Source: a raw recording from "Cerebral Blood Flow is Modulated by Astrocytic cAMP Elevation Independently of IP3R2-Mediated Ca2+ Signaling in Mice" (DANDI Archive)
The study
The authors ask whether a rise in cAMP in mouse cortical astrocytes, which wrap the brain's blood vessels, changes vessel diameter, and whether this needs calcium release through the IP3 receptor type 2. Across the collection, astrocyte cAMP, astrocyte calcium or labelled plasma was imaged; optical cAMP production, IP3R2 knockouts, startle and whisker stimulation are among the conditions.

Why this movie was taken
It is one of several whisker-stimulation recordings (30 s, 1 min or 2 min). This male C57BL/6J mouse, about 20 weeks old, received 2 min of stimulation; its start time is not stored, and whether the mouse was awake is not stated. Somatosensory cortex is seen from above with a one-photon macroscope (560 nm excitation). Astrocytes carry Pink Flamindo, brighter when cAMP rises; vessels are dark and single cells unresolved. Left: fluorescence, fixed contrast. Right: smoothed change from the first 40 s, black -2% to white +2%, with each pixel's slow trend removed, which could also hide slow real changes. Raw rate 5 Hz; each of 160 frames averages 10 of every 20 raw frames, so one per 4 s, 0 to 636 s. Motion is uncorrected; blood volume, movement and bleaching also affect brightness. No spatial scale.

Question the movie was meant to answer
Does astrocyte cAMP signal in the somatosensory cortex change with whisker stimulation, and if so, when, where and in which direction?

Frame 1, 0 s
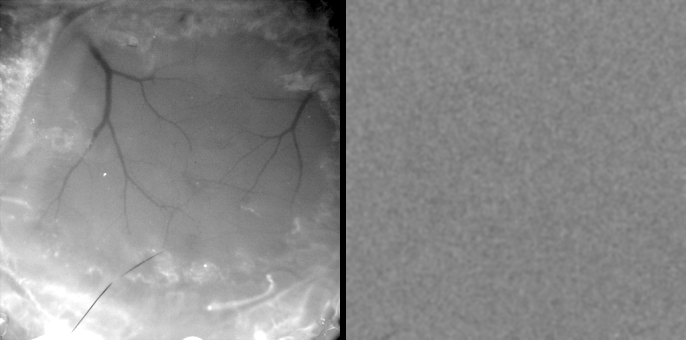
The astrocytes of this somatosensory cortex are at their reference state. They tile the tissue and wrap its vessels with endfeet, and Pink Flamindo in them brightens when cAMP rises. Two pial vessel trees branch and taper across the cortex, dark because haemoglobin absorbs the excitation and emitted light. Whether they are arteries or veins cannot be told from one frame. The diffuse glow between them pools many astrocytes and their fine processes, along with some background.

Whisker deflection normally drives the barrel cortex through the thalamus, and within seconds local arterioles dilate and blood volume rises. Astrocytes make cAMP when Gs-coupled receptors, such as β-adrenergic receptors for noradrenaline, activate adenylyl cyclase; phosphodiesterases break it down. A cAMP response confined to a patch would suggest local sensory drive, while a cortex-wide one would fit arousal and noradrenaline release better. Added blood would absorb more light and could mimic a fall in cAMP or mask a rise.

The change map is near zero everywhere, with only fine grain and no patch or vessel pattern. Since this frame belongs to the 40 s baseline, that flatness is partly built in: it shows no local departure from baseline, but does not give the absolute resting cAMP level.

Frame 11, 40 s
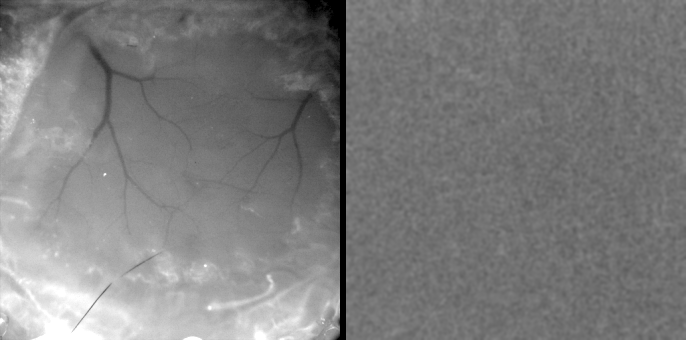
The astrocytes show no local cAMP response in these 40 s. Instead, Pink Flamindo fluorescence sinks slightly almost everywhere, from just above the baseline mean to a few tenths of a percent below it, unevenly and lowest at 40 s. At that point the central and lower areas are a little darker than the upper side, but no bounded patch marks a whisker territory.

The pial trees keep their branching and apparent calibre, so no large dilation is visible, though a small rise in parenchymal blood volume would not show as wider vessels. A shared decline could mean slightly lower astrocyte cAMP, for example through less noradrenergic drive, or more absorption by blood. It also reaches the margins outside the clear cortex, however, so bleaching, lamp drift or an imperfect trend correction explain it at least as well. Because the baseline spans most of this interval and stimulus onset is unknown, the dip cannot yet be tied to whisker input.

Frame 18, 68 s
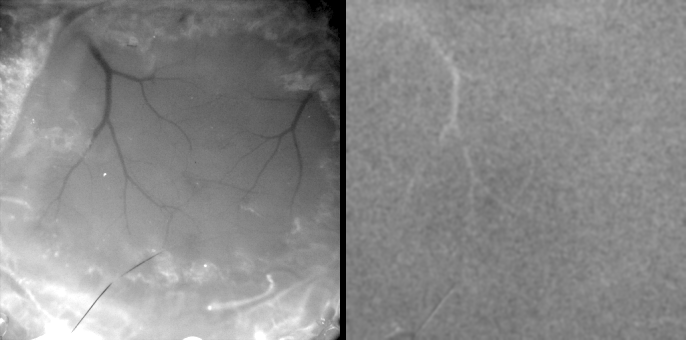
The cortex gives its first structured response between 64 and 68 s, and it looks mainly vascular. The left pial tree brightens along its trunk and several daughter branches, by about 0.3% relative to the tissue beside it, while the right tree gains only about 0.1%. The surrounding signal also rises, most in the upper and right cortex, but the tissue around the left tree's lower branches lags and stays about 0.15% darker than its surroundings.

Vessels and tissue changing together within one 4 s step fit functional hyperaemia at the start of whisker stimulation. In five other recordings, from this and other mice, the same pair appears at 64 to 72 s, so onset is probably just before 68 s. At 560 nm, oxygenated haemoglobin absorbs less than deoxygenated: a draining vein would brighten as it carries more oxygenated blood, while extra blood dims the activated tissue. This would make the left tree probably venous. The trunk's apparent width stays the same and the field barely moves, so constriction or movement is unlikely to explain the brightening.

The wider rise could be astrocyte cAMP, but one frame cannot establish that. The earlier 40 s dip was probably fluctuation, since it reversed by 44 s.

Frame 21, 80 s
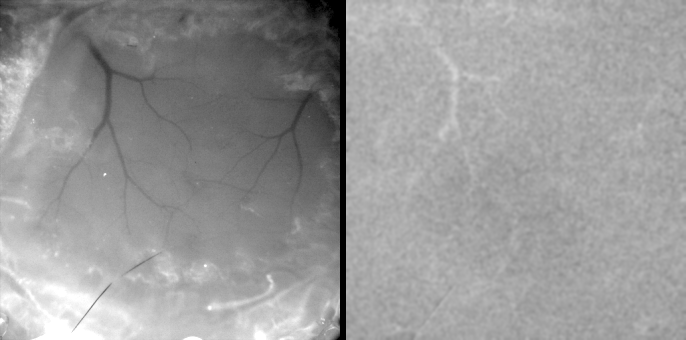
The cortex adds a broad rise in Pink Flamindo signal to its vascular response, reaching about 0.65% above baseline at 80 s. The rise builds over four frames and reaches nearly all tissue, while a diffuse patch around the left tree's lower branches and toward the midline between the trees lags, 0.15 to 0.2% darker than its surroundings since 68 s.

Widespread astrocyte cAMP production, probably through noradrenaline and β-adrenergic receptors, could spread this far, although 10 s of startling air puffs raised no detectable astrocyte cAMP in mouse auditory cortex (PMC6981284). The margins outside the clear cortex brighten by as much as the cortex, so illumination or another shared optical change explains the rise at least as well. The lagging patch is probably the activated whisker territory, where extra blood absorbs light; the same patch appears in the same place when this mouse is given 30 s of stimulation. A weaker local cAMP increase would look similar, but would probably not begin within 4 s.

The left trunk and side branch stay about 0.3% brighter than their flanks, down from 0.4% at 72 s, as finer branches fade into the rising tissue. The right tree has stayed about half as bright since 72 s, so the vascular change is not confined to the left; calibre looks unchanged.

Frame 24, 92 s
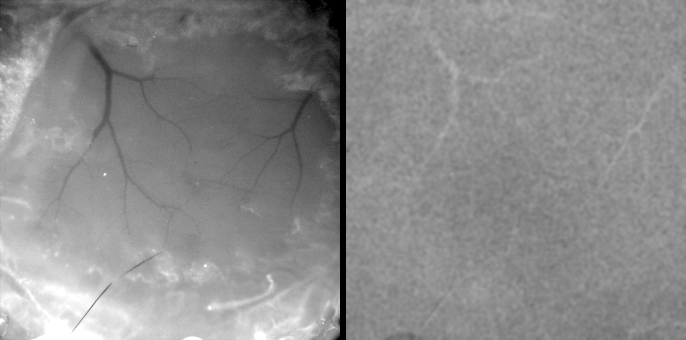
The broad Pink Flamindo rise is already reversing, while the regional vascular response holds. The rise lasts through 84 s, weakens by 88 s and by 92 s has lost roughly half its height, leaving most tissue only slightly above baseline. Phosphodiesterases could be clearing astrocyte cAMP as drive wanes, but so quick a fall, shared by the margins outside the clear cortex, fits a lamp or other shared optical fluctuation at least as well. This weakens the 80 s suggestion of cAMP production.

The patch between the trees, below the left tree's main fork, stays 0.15 to 0.2% darker than its surroundings and is now near baseline. Its steady contrast through the wider rise and fall shows a real regional difference, probably blood volume in activated cortex, though less local cAMP remains possible.

The left trunk stays brighter than the tissue, but its contrast has halved from 0.4% at 72 s to about 0.2%. The right tree remains brighter than its flanks throughout, fainter at 88 s and clearer at 92 s. The cortex hardly moves over this interval, so changing blood oxygenation fits these signals better than movement; neither tree visibly changes calibre.

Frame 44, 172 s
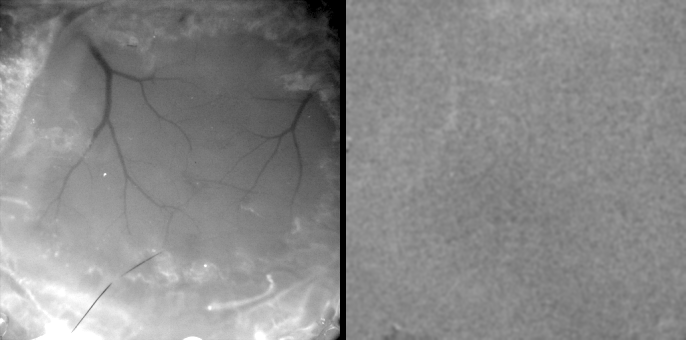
The cortex keeps a local response through this interval without a clear astrocyte cAMP build-up. Pink Flamindo recovers to about 0.4% around 104 s, falls by 120 s, rises again to about 0.3% at 160 to 168 s and is about 0.15% above baseline at 172 s. These swings are shared with the margins, so lamp output or another shared optical change fits better than repeated cAMP build-up and clearance, although a small arousal-linked cAMP rise is possible.

The patch between the trees stays darker than its surroundings by a nearly constant 0.1 to 0.2%, whichever way the wider signal moves. A contrast that appears in one step and then holds for over 100 s fits extra blood in the activated whisker territory; visual stimulation similarly dims even GFP, which does not sense cAMP, in mouse visual cortex (PMC12119086). Lower local cAMP cannot be excluded, and the blurred edge leaves the territory's outline uncertain.

The left trunk fades towards the tissue by about 112 to 120 s and stays only faintly brighter. The branch running through the patch darkens, most distinctly at 160 s, probably through more or less oxygenated blood. Neither tree visibly changes calibre, so sustained pial dilation is not evident.

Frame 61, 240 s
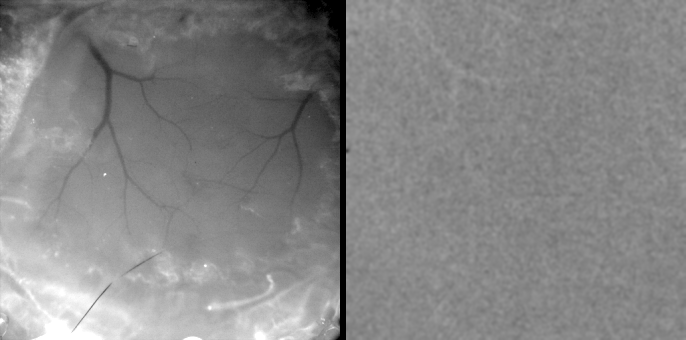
The activated cortex returns to its resting blood state, and the left pial tree then swings opposite to its 68 s response. The patch between the trees holds its darkness until 184 s, halves by 188 s and is gone by 196 s, about 120 s after it appeared, matching 2 min of whisker stimulation. In this mouse's 30 s recording the patch is gone by about 104 s, so it follows the stimulus length.

As the patch clears, the left tree darkens from 188 s along its trunk and the branch running from the patch, to about 0.15% below its flanks at 196 s. It is fainter from 204 s and gone by 216 s; the right tree shows little. A similar dark phase follows the shorter stimuli at correspondingly earlier times. If this tree is venous, blood draining the patch is briefly less oxygenated, perhaps because flow falls before oxygen use does. Post-stimulus undershoots of artery calibre and blood volume occur in some anaesthetised mice (PMC7317444). Trunk width is unchanged and the cortex hardly moves, so dilation or movement is unlikely.

Astrocyte Pink Flamindo shows no matching local change. The broad signal falls to near baseline by 192 s, shared with the margins, and lifts briefly at 236 s. By 240 s the upper left trunk is faintly bright again.

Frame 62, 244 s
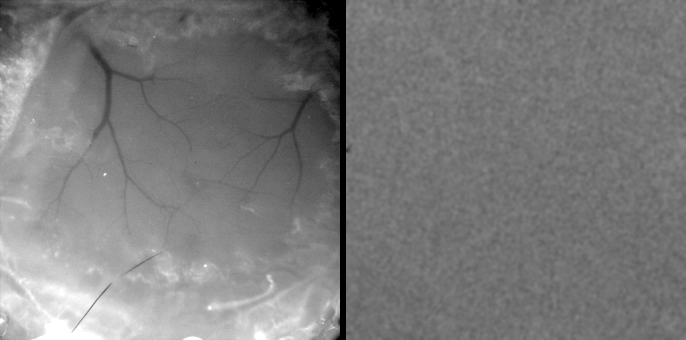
The cortex dims almost uniformly within 4 s, with Pink Flamindo going from slightly above baseline to a few tenths of a percent below it, slightly lower in the lower cortex. No bounded patch appears between the trees, so this is not a local whisker-territory response.

A real fall in astrocyte cAMP would need noradrenergic or other Gs drive to drop and phosphodiesterases to clear the messenger, which probably takes longer than one 4 s step. The margins outside the clear cortex dim by about as much, so a lamp fluctuation or a brief widespread rise in blood absorption explains the fall better. The drop resembles the 40 s dip, which reversed within one frame, so this single frame does not establish a lasting decline.

The faint brightening of the upper left trunk and side branch is lost in the same step, and neither tree visibly changes calibre, so no separate vascular response is evident.

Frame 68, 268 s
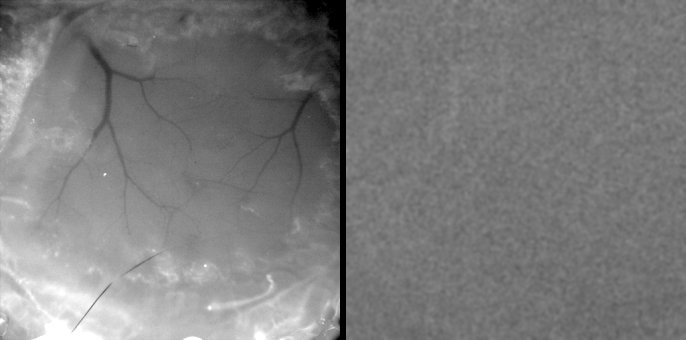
The astrocytes show no sustained cAMP change over these 24 s. Pink Flamindo stays low at 248 s, partly recovers by 252 s, sinks again by 260 s, lifts at 264 s and falls back at 268 s, always within a few tenths of a percent of baseline. The 244 s drop therefore looks like one phase of a recurring fluctuation. Swings that reverse within one or two frames and extend into the margins fit lamp output or widespread blood absorption better than repeated cAMP production and breakdown.

The lower cortex stays slightly dimmer than the upper, but the patch between the trees does not return as a distinct area, so there is no sign of a persisting whisker-territory response.

The left trunk is again faintly brighter than its surroundings at 268 s, as it was weakly at 248 and 260 s. Slightly more oxygenated blood or small movement could explain this; neither tree visibly changes calibre.

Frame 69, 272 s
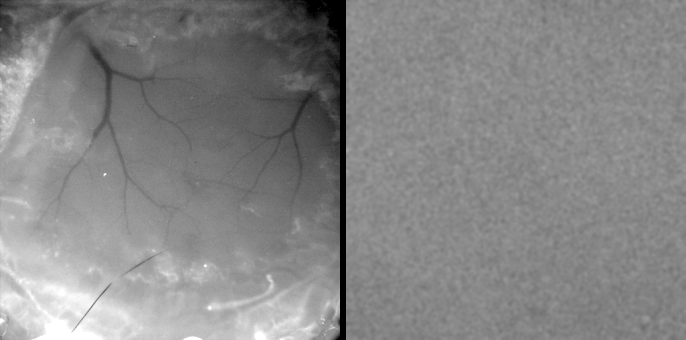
The astrocytes still show no distinct cAMP response. Pink Flamindo rises almost uniformly between 268 and 272 s, by about 0.3%, from slightly below baseline to slightly above it. The rise reaches the margins outside the clear cortex and is about as large as the preceding swings, so lamp output or a brief, widespread fall in blood absorption explains it better than synchronous cAMP production. A small arousal-linked cAMP rise through noradrenaline cannot be excluded, but it would have to persist or build over later frames to be convincing.

The upper cortex remains slightly brighter than the lower, and no bounded patch reappears between the trees, so there is no sign of renewed local whisker drive. The left trunk's faint excess over its flanks shrinks from about 0.1 to 0.05%, little more than its usual frame-to-frame variation, and neither tree visibly changes calibre. This step therefore carries no separate vascular response.

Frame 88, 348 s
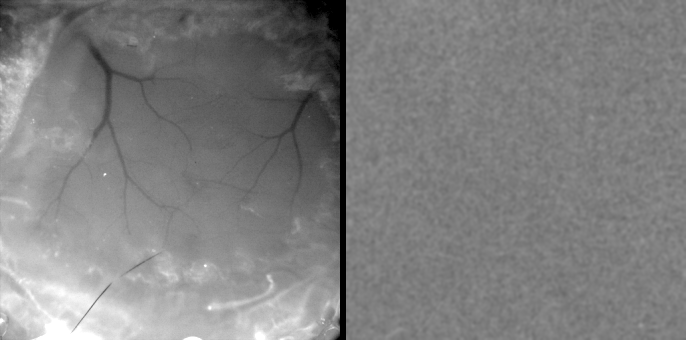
The astrocytes show no sustained cAMP change over these 76 s. The 272 s rise does not persist: Pink Flamindo is below baseline by 284 s, 0.1 to 0.2% above it from 296 to 324 s, and at or slightly below it again at 336 and 348 s. These shifts span the cortex and its margins, so fluctuating lamp output or blood absorption still explains them better than repeated cAMP production and breakdown. No bounded patch returns between the trees, so there is no sign of renewed whisker drive.

The left trunk stays faintly brighter than its flanks, by about 0.1% on average, with frame-to-frame variation that makes it clearest near 284 and 324 s and indistinct by 348 s. This is more a weak standing offset than a series of vascular events. It could come from slightly more oxygenated blood, but fitting a slow trend through the earlier strong trunk response can leave such an offset; neither tree visibly changes calibre. If stimulation ran from just before 68 s to about 186 s, as inferred, this is unstimulated cortex without a delayed astrocyte response.

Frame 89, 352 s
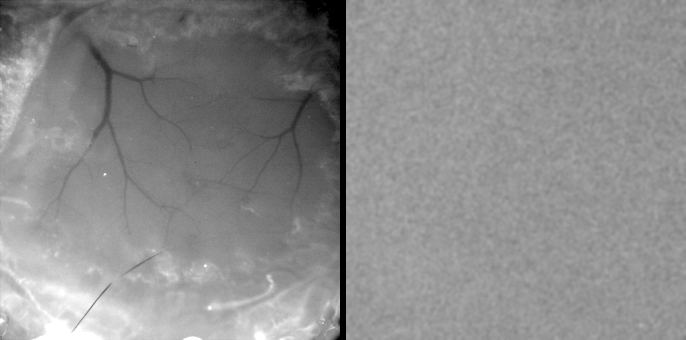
The astrocytes show no distinguishable cAMP response in this step. Pink Flamindo rises almost uniformly by about 0.3 to 0.4% between 348 and 352 s, from around baseline to a few tenths of a percent above it. The lift reaches the margins outside the clear cortex and has about the size and speed of the 244 and 272 s steps, so lamp output or a brief, widespread fall in blood absorption explains it better than cAMP production starting in all astrocytes together. An arousal-linked noradrenaline pulse could act this broadly, but the cAMP it raises would probably build and outlast one 4 s step, so only persistence over later frames would support it.

The lower left cortex lifts perhaps slightly more than the rest, without a bounded edge, and no patch returns between the trees, so nothing points to local whisker drive. Neither vessel tree stands out from the tissue or visibly changes calibre, so there is no separate vascular response.

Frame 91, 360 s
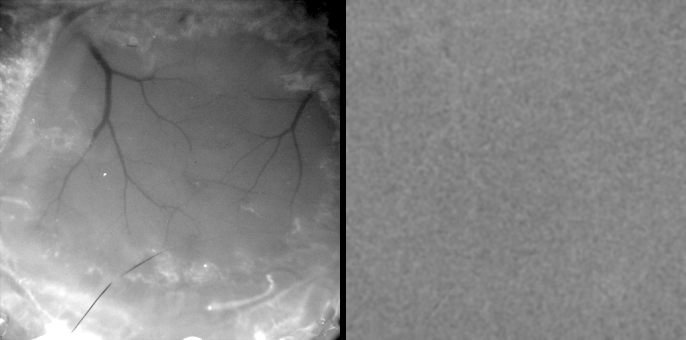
The astrocytes do not sustain the 352 s lift, so it was not the start of a lasting cAMP rise. Pink Flamindo holds at 356 s, then falls by 360 s to near baseline, losing about 0.3%, slightly more in the lower cortex than the upper. The plateau lasted only two frames, and the fall reaches the margins outside the clear cortex. Lamp output or widespread blood absorption therefore still explains it better than cAMP made and then cleared by phosphodiesterases, although a very brief noradrenergic pulse cannot be excluded.

At 360 s the upper left trunk is again faintly brighter than the tissue around it, as at several earlier low points. Slightly more oxygenated blood could do this, but the fibre outside the clear cortex also shows a faint edge, so slight movement is at least as likely. Neither tree visibly changes calibre, and no bounded patch appears between them, so there is no sign of local whisker drive.

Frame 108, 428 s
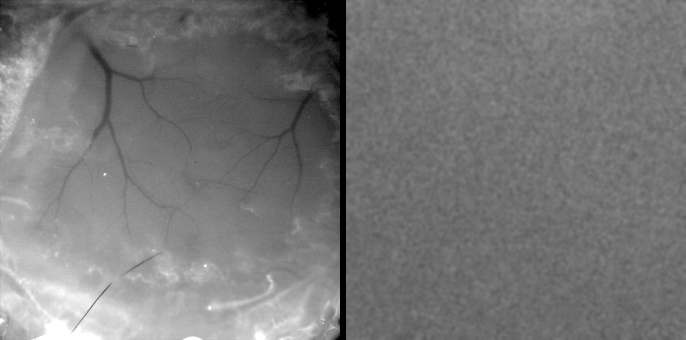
The astrocytes show no rise in cAMP over these 68 s. Pink Flamindo holds near baseline through 396 s, slips to about 0.1% below it by 404 s, stays there through 420 s and sinks further at 424 and 428 s. Only at the last frame is the loss clearly uneven, with the lower left cortex about 0.3% down and the upper cortex about 0.1%.

Phosphodiesterases could lower cAMP over such intervals as noradrenergic drive wanes. But the signal falls in two short steps around a plateau rather than in one steady decline, the dimming has no bounded edge, extends into the lower margin outside the clear cortex and is no deeper than earlier dips. Uneven illumination or slightly more blood absorption fits at least as well. If stimulation ended near 186 s, as inferred, a whisker-evoked cause is unlikely.

The upper left trunk is slightly brighter than usual at 384 s, within its frame-to-frame variation. Neither tree visibly changes calibre.

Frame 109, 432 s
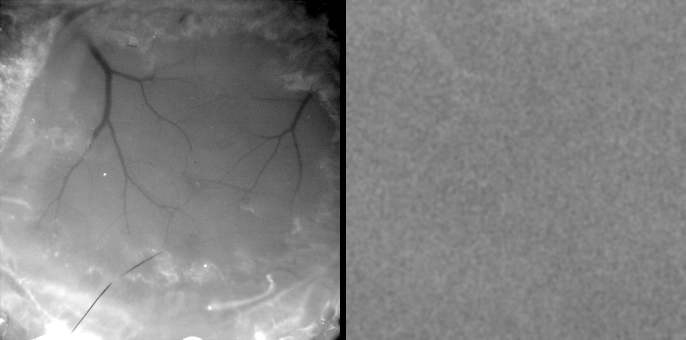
The astrocytes' low signal reverses within one 4 s step, so it was probably not a loss of cAMP. Pink Flamindo lifts by about 0.3%, from slightly below baseline to about baseline or just above. The lower left cortex, which was lowest at 428 s, gains most, about 0.4%, largely erasing the upper-to-lower difference. Rebuilding a depleted cAMP pool would probably take longer. The lower margin outside the clear cortex brightens too, so lamp output or a brief fall in blood absorption explains the rebound better, as with the 272 and 352 s steps. A noradrenergic pulse would need support from persistence.

The upper left trunk and the start of its side branch are faintly brighter than the surrounding tissue, as they have been in most frames since 240 s. Neither tree visibly changes calibre, and no bounded patch between them suggests whisker drive.

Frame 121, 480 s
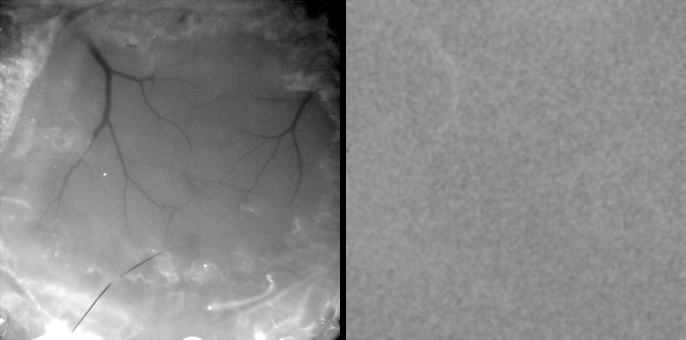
The cortex holds a small, broad lift in Pink Flamindo signal, but the astrocytes show no clear cAMP build-up. The tissue is about 0.2% above baseline by 436 to 440 s and stays 0.2 to 0.3% above it through 480 s, so the 432 s rebound lasted longer than the two-frame plateau at 352 s. Such persistence would suit a weak, widespread noradrenergic rise in cAMP. However, the signal hardly climbs after its quick start and the margins outside the clear cortex share it, so illumination drift, imperfect detrending or slightly less absorbing blood explain it at least as well.

The left tree's trunk remains about 0.1% brighter than its flanks through the interval, and a little more at 480 s, when it stands out from its upper end to below the first fork. This fits its standing offset since 240 s, with small frame-to-frame variation, better than new vascular events; calibre looks unchanged and the right tree is much fainter. Well after the inferred stimulus end, nothing here suggests whisker drive.

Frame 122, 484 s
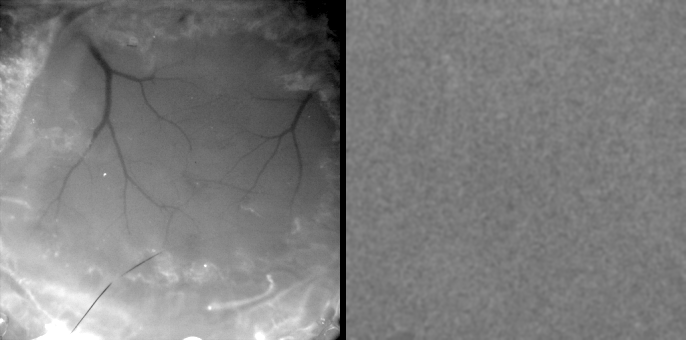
The astrocytes lose the small lift held since about 440 s in a single 4 s step, so it was probably not a sustained cAMP rise. Pink Flamindo falls almost uniformly by about 0.3%, from slightly above baseline to about baseline or just below. The lower cortex ends a little dimmer than the upper. Clearing cAMP would require phosphodiesterases to act almost simultaneously across all the astrocytes, and the margins outside the clear cortex dim too. A lamp fluctuation or a brief, widespread rise in blood absorption therefore explains the fall better, as with the similar step at 244 s.

The left trunk's continuous brightening at 480 s largely disappears, leaving at most a faint trace near its upper end. So brief a change fits passing oxygenation or slight movement better than lasting constriction, and neither tree visibly changes calibre. No bounded patch appears between the trees, so nothing suggests local whisker drive.

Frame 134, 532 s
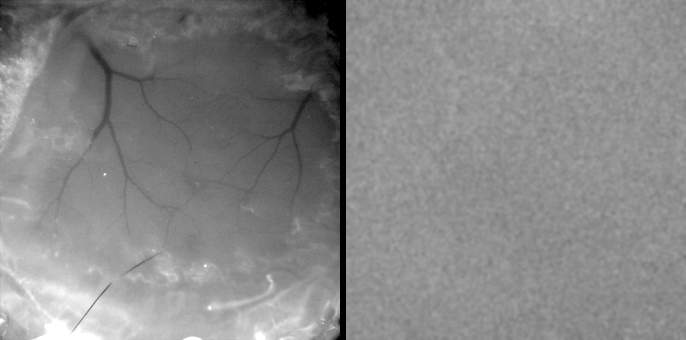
The cortex brightens broadly towards the end of this interval, but the astrocytes give no clear sign of a cAMP response. Pink Flamindo wavers around baseline, with a very small lift at 500 s that is lost by 516 s, then rises through 524 s to about 0.3% above baseline at 532 s. A climb across several frames would suit a weak, arousal-linked noradrenergic drive better than the earlier 4 s steps. However, the margins outside the clear cortex rise too, so lamp output, imperfect detrending or less blood absorption remain at least as likely.

The tissue below the left tree's fork, toward the midline, sits slightly darker than its surroundings, by 0.1% or less. This difference has deepened slowly since about 260 s, without the abrupt start or the depth of the patch seen during the inferred stimulus. Uneven trend removal could leave it, because the untreated brightness shows no new fall there. It therefore does not argue against the earlier patch being activated whisker territory.

The left trunk stays faintly brighter than its flanks, within its usual variation, and neither tree visibly changes calibre.

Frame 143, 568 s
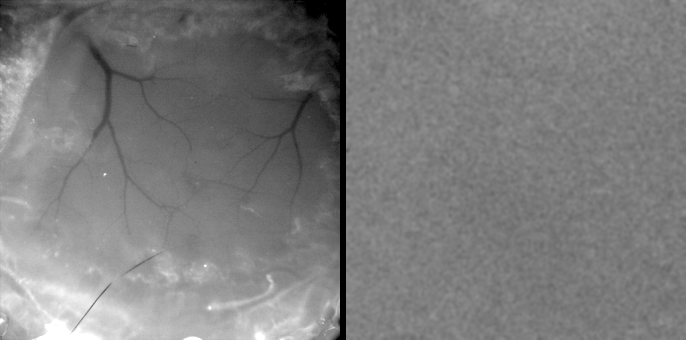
The broad lift in Pink Flamindo signal drains away over these 36 s, so the climb that ended at 532 s did not start a lasting astrocyte cAMP rise. The signal dips slightly at 536 s, recovers by 544 s, most in the lower left cortex, then falls through 552 and 560 s to about baseline at 568 s, with the lower cortex a little dimmer than the upper. Phosphodiesterases clearing a small, noradrenaline-driven cAMP pulse could take tens of seconds, so this slower fall fits that idea better than the earlier 4 s steps did. However, the margins outside the clear cortex follow it, so illumination drift, imperfect detrending or rising blood absorption remain at least as likely.

The left trunk brightens faintly at 536 s and more clearly at 556 s, when its side branch joins, then fades by 568 s. Passing changes in blood oxygenation or slight movement could cause this; neither tree visibly changes calibre, and no bounded patch suggests whisker drive.

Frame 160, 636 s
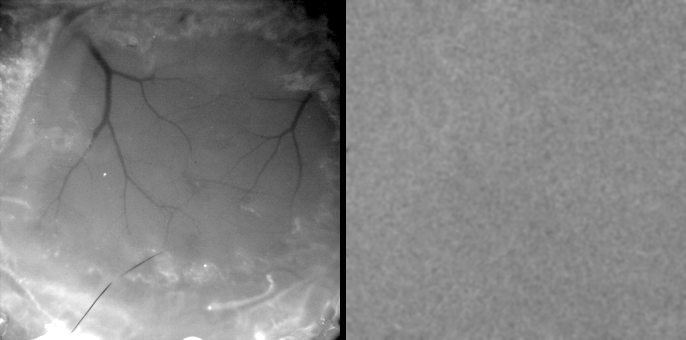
The astrocytes end the recording without a sustained cAMP response. Pink Flamindo lifts unevenly from 568 to 592 s, to about 0.2% above baseline, drops by 596 s, most between the trees and in the lower cortex, then stays near or slightly above baseline through 636 s. This rise and fall is no larger than earlier swings, so illumination, detrending or blood absorption explains it at least as well as a weak noradrenergic pulse.

The area between the trees is slightly darker than its surroundings, most visibly around 596 to 600 s, as part of the slow, shallow difference seen since about 260 s. Uneven trend removal could produce it, and it lacks the sharp start and end of the stimulus-period patch. The left trunk is only faintly visible, and neither tree visibly changes calibre.

Over the whole movie, the clearest response is vascular: a patch dark from 68 to about 188 s, with the left tree brightening at its start and darkening at its end. Its 120 s length, and its recurrence in this mouse's 30 s recording, tie it to whisker input, although the stimulus time was not recorded. A small, slow or blood-masked cAMP change could still have been missed, particularly because slow trends were removed.

